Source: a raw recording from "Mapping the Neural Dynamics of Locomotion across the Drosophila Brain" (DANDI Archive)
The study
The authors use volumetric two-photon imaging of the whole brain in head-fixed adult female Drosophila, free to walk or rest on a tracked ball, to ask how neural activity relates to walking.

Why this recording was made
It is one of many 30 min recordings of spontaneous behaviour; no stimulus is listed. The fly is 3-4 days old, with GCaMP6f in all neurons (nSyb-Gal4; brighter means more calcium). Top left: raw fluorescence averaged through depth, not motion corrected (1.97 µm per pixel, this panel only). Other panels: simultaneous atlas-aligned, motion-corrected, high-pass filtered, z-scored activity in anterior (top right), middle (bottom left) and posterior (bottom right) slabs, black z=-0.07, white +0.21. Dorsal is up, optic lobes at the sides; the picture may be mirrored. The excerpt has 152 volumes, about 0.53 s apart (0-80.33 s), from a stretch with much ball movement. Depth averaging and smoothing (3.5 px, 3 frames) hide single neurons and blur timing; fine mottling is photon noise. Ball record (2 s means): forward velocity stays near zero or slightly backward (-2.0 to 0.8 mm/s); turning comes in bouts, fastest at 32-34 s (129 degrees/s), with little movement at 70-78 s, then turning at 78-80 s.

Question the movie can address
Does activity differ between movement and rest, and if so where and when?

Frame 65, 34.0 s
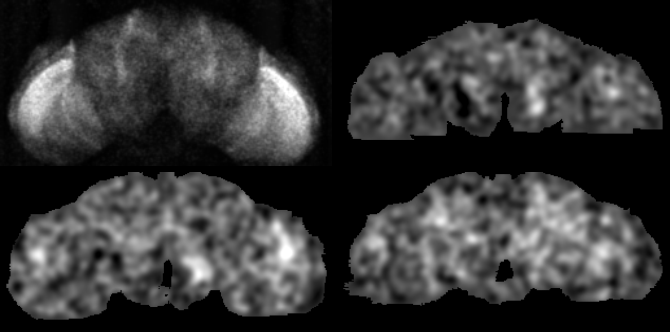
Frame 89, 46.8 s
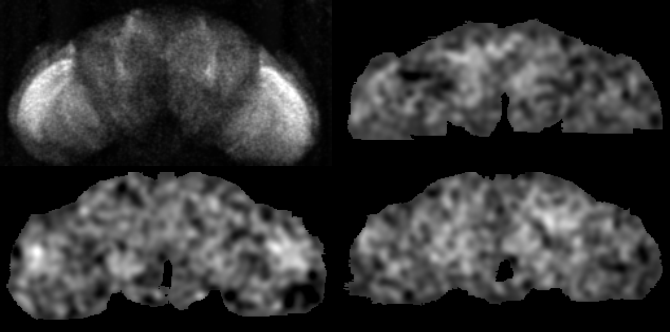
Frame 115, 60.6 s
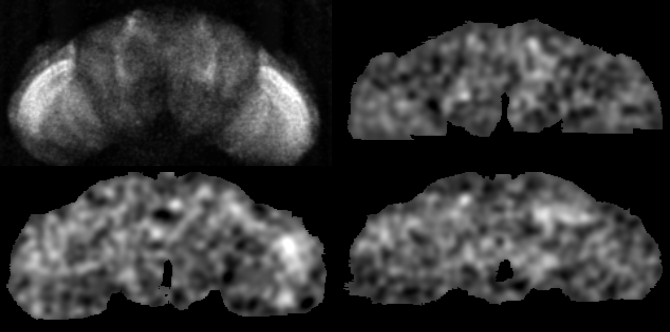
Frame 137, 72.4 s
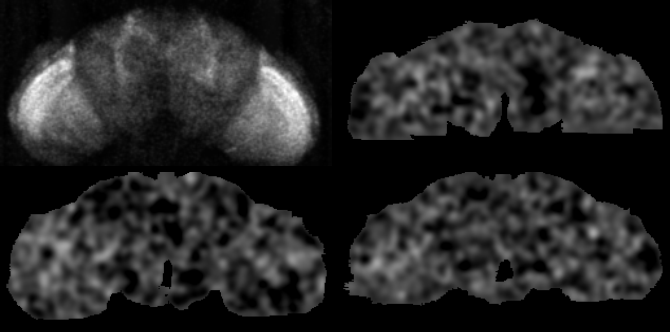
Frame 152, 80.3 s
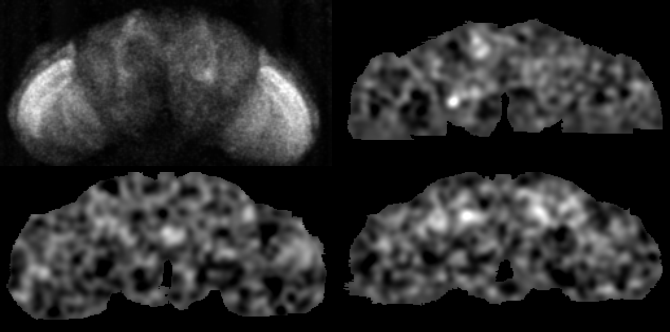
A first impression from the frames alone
One premotor focus builds up while the ball is nearly still and the posterior brain is quiet, around or before the next bout. Seen: at 50.0 s both members are moderately active; by 52.7 s one compact focus is the strongest signal in the three activity panels while posterior neuropil is still quiet; posterior bursts follow by 54.8 s. Ball rotation averages 3-4 degrees/s over 48-52 s. Inference: turn preparation or a side choice formed before shared movement drive arrives. The order near 52 s is uncertain because of 2 s ball means and three-frame smoothing.

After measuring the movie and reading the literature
One-sided brain spot lights up before a turn
Once in an 80-second recording, while a fly was almost still on its ball, one small spot on one side of the front of its brain became the brightest signal on display for about three seconds before wider movement-linked activity returned, but this did not happen before the fly's other movement bouts and the direction it then turned is not recorded.

The tests that the preparation idea needs came out against it or could not be run. Build-up of the focus preceded 1 of 7 movement onsets in this fly and 5 of 34 across six flies, and 35% of control locations did as well. The small early rise in the average is not specific to the site, and left-right asymmetry does not grow before onset. Onsets here are rises of the posterior signal, standing in for ball or leg onset. Whether the active side predicts turn direction cannot be tested, because turning is stored without sign and there is no leg video.

What is seen is one clear event. In a still period (48-52 s, 3-4 degrees/s), a small ventromedial patch in the image-left anterior brain rose from 85 to 240 display units while the posterior neuropil was at its minimum; posterior activity turned up at about 53.7 s, some 3 s after the focus. From 50.5 to 53.2 s it was the brightest patch in the activity panels. Image shift was at most 0.35 px and unrelated to it. By an amplitude rule set after seeing the event, 1 of 161 mirrored grid pairs qualifies, the one at this location. The depth-averaged raw panel does not show it, so it rests on the processed data. Smoothing can advance a rise by about half a second, not three.

The place looks like the lateral accessory lobe/vest region, which feeds steering descending neurons; this is inferred from position. It is where left and right differ most in the anterior slab in 3 of 6 flies. Its asymmetry is equal in rest and movement in this fly. I had suspected a slow side preference, because the right member exceeds the left from 13 to 39 s; surrogate data give mean-removed runs as long in 75% of cases, so that claim is dropped. Left and right are oppositely correlated in only 3 of 6 flies.

The best reading is a transient one-sided signal in a steering-related region that is partly independent of global movement drive and happened to fall before one bout. Small leg or posture changes on the still ball remain possible. The nearest work that I opened shows DNa02 carrying latent steering drives in immobile flies and rising about 250 ms before movement. Whole-brain imaging reports turn-related LAL components and early posterior-slope activity. The source abstract reports activity that anticipates movement; the paper itself was not readable. What is left as new is a single spontaneous, seconds-long event, not a rule. Signed, full-rate ball data across 30 minutes would decide it.

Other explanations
1) Turn preparation or side choice (about 0.1 for this event; as a general rule about 0.05). For: the focus led the posterior rise by about 3 s; latent steering signals are known in DNa02. Against: 5 of 34 onsets show build-up; control locations do as well (35% equal or exceed); the mean early rise, +0.26 SD (CI 0.05-0.47), is matched or exceeded at 32.5% of control pairs (control mean +0.19); |L-R| is flat, 0.89-1.02 SD, from -3.2 to +1.1 s, and side before and after onset agrees in 59% (r=0.47; 10 of 13 for large early differences). Side choice against turn direction cannot be tested: ball turning is unsigned. 2) Leg movement, grooming, struggle or posture on a still ball (about 0.25): no leg video; the posterior signal being at its minimum is weak evidence against. 3) Carry-over from the previous bout (about 0.1): the right focus stays high at 14-18 s and the left at 42-44 s in rest; but here the signal rises from 85 to 240. 4) Motion, noise or processing artefact (about 0.05): checks are against it, but it cannot be checked in unprocessed volumes.

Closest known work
Nearest: PMC12279373 (opened, passages). DNa02 rates rise about 250 ms before movement onset and lateralised odour responses persist in immobile flies, called latent steering drives; LAL pre-motor cells are discussed. Same: one-sided steering-related activity without movement. Differs: identified cells, evoked by stimuli, sub-second lead. Left as new: only that one spontaneous, seconds-long event is seen in a pan-neuronal recording. PMC10168698 (opened): LAL-PS and posterior-slope components differ with turn direction; some posterior-slope components rise before walk onset. PMC6395010 (opened): turn-related antisymmetric components; spontaneous voltage switching in nodulus and contralateral protocerebral bridge, compared there with moth LAL flip-flop. PMC12778575 (opened): right-left differences in five steering DN types precede turning. PMC4917559 (opened): LAL review, flip-flop firing in moths. PMC13641763 (opened): LAL-oscillator model of scanning in ants. PMC4841782 (abstract only): zebrafish turning region, analogy only.

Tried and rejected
Went against the reading: (a) build-up before onset, 5 of 34, 35% of 154 control pairs as high; my first version of this test missed the index event, so it was corrected until it found it. Control pairs are scaled by their own noise, which makes them lenient. (b) Early mean rise not specific to the site. (c) A slow side state, which I had proposed: R exceeds L in all frames from 13.5 to 38.9 s, a run of 26 s, but with the mean removed the longest run is 14.4 s, equalled by 75% of phase-randomised surrogates; L-R autocorrelation at 5 s is 0.14, equalled at 22% of control pairs. Dropped. (d) Left and right partial correlation is negative in 3 of 6 flies (-0.22, -0.10, -0.35) and positive in 3 (0.13, 0.20, 0.43), so true alternation is not general. (e) |L-R| does not track turn speed. (f) Raw-panel confirmation failed. (g) Choosing the more active side inflates build-up, so the unselected mean is used. Onsets are crossings of the posterior signal, not ball or legs. Could processing produce it? Slab averaging, 3.5 px and three-frame smoothing can widen and advance a rise by about half a second, not 3 s; high-pass filtering and clipping at zero exaggerate left-right contrast; the excerpt was chosen for variable ball movement and is 80 s of 30 min, so one event may be unrepresentative.

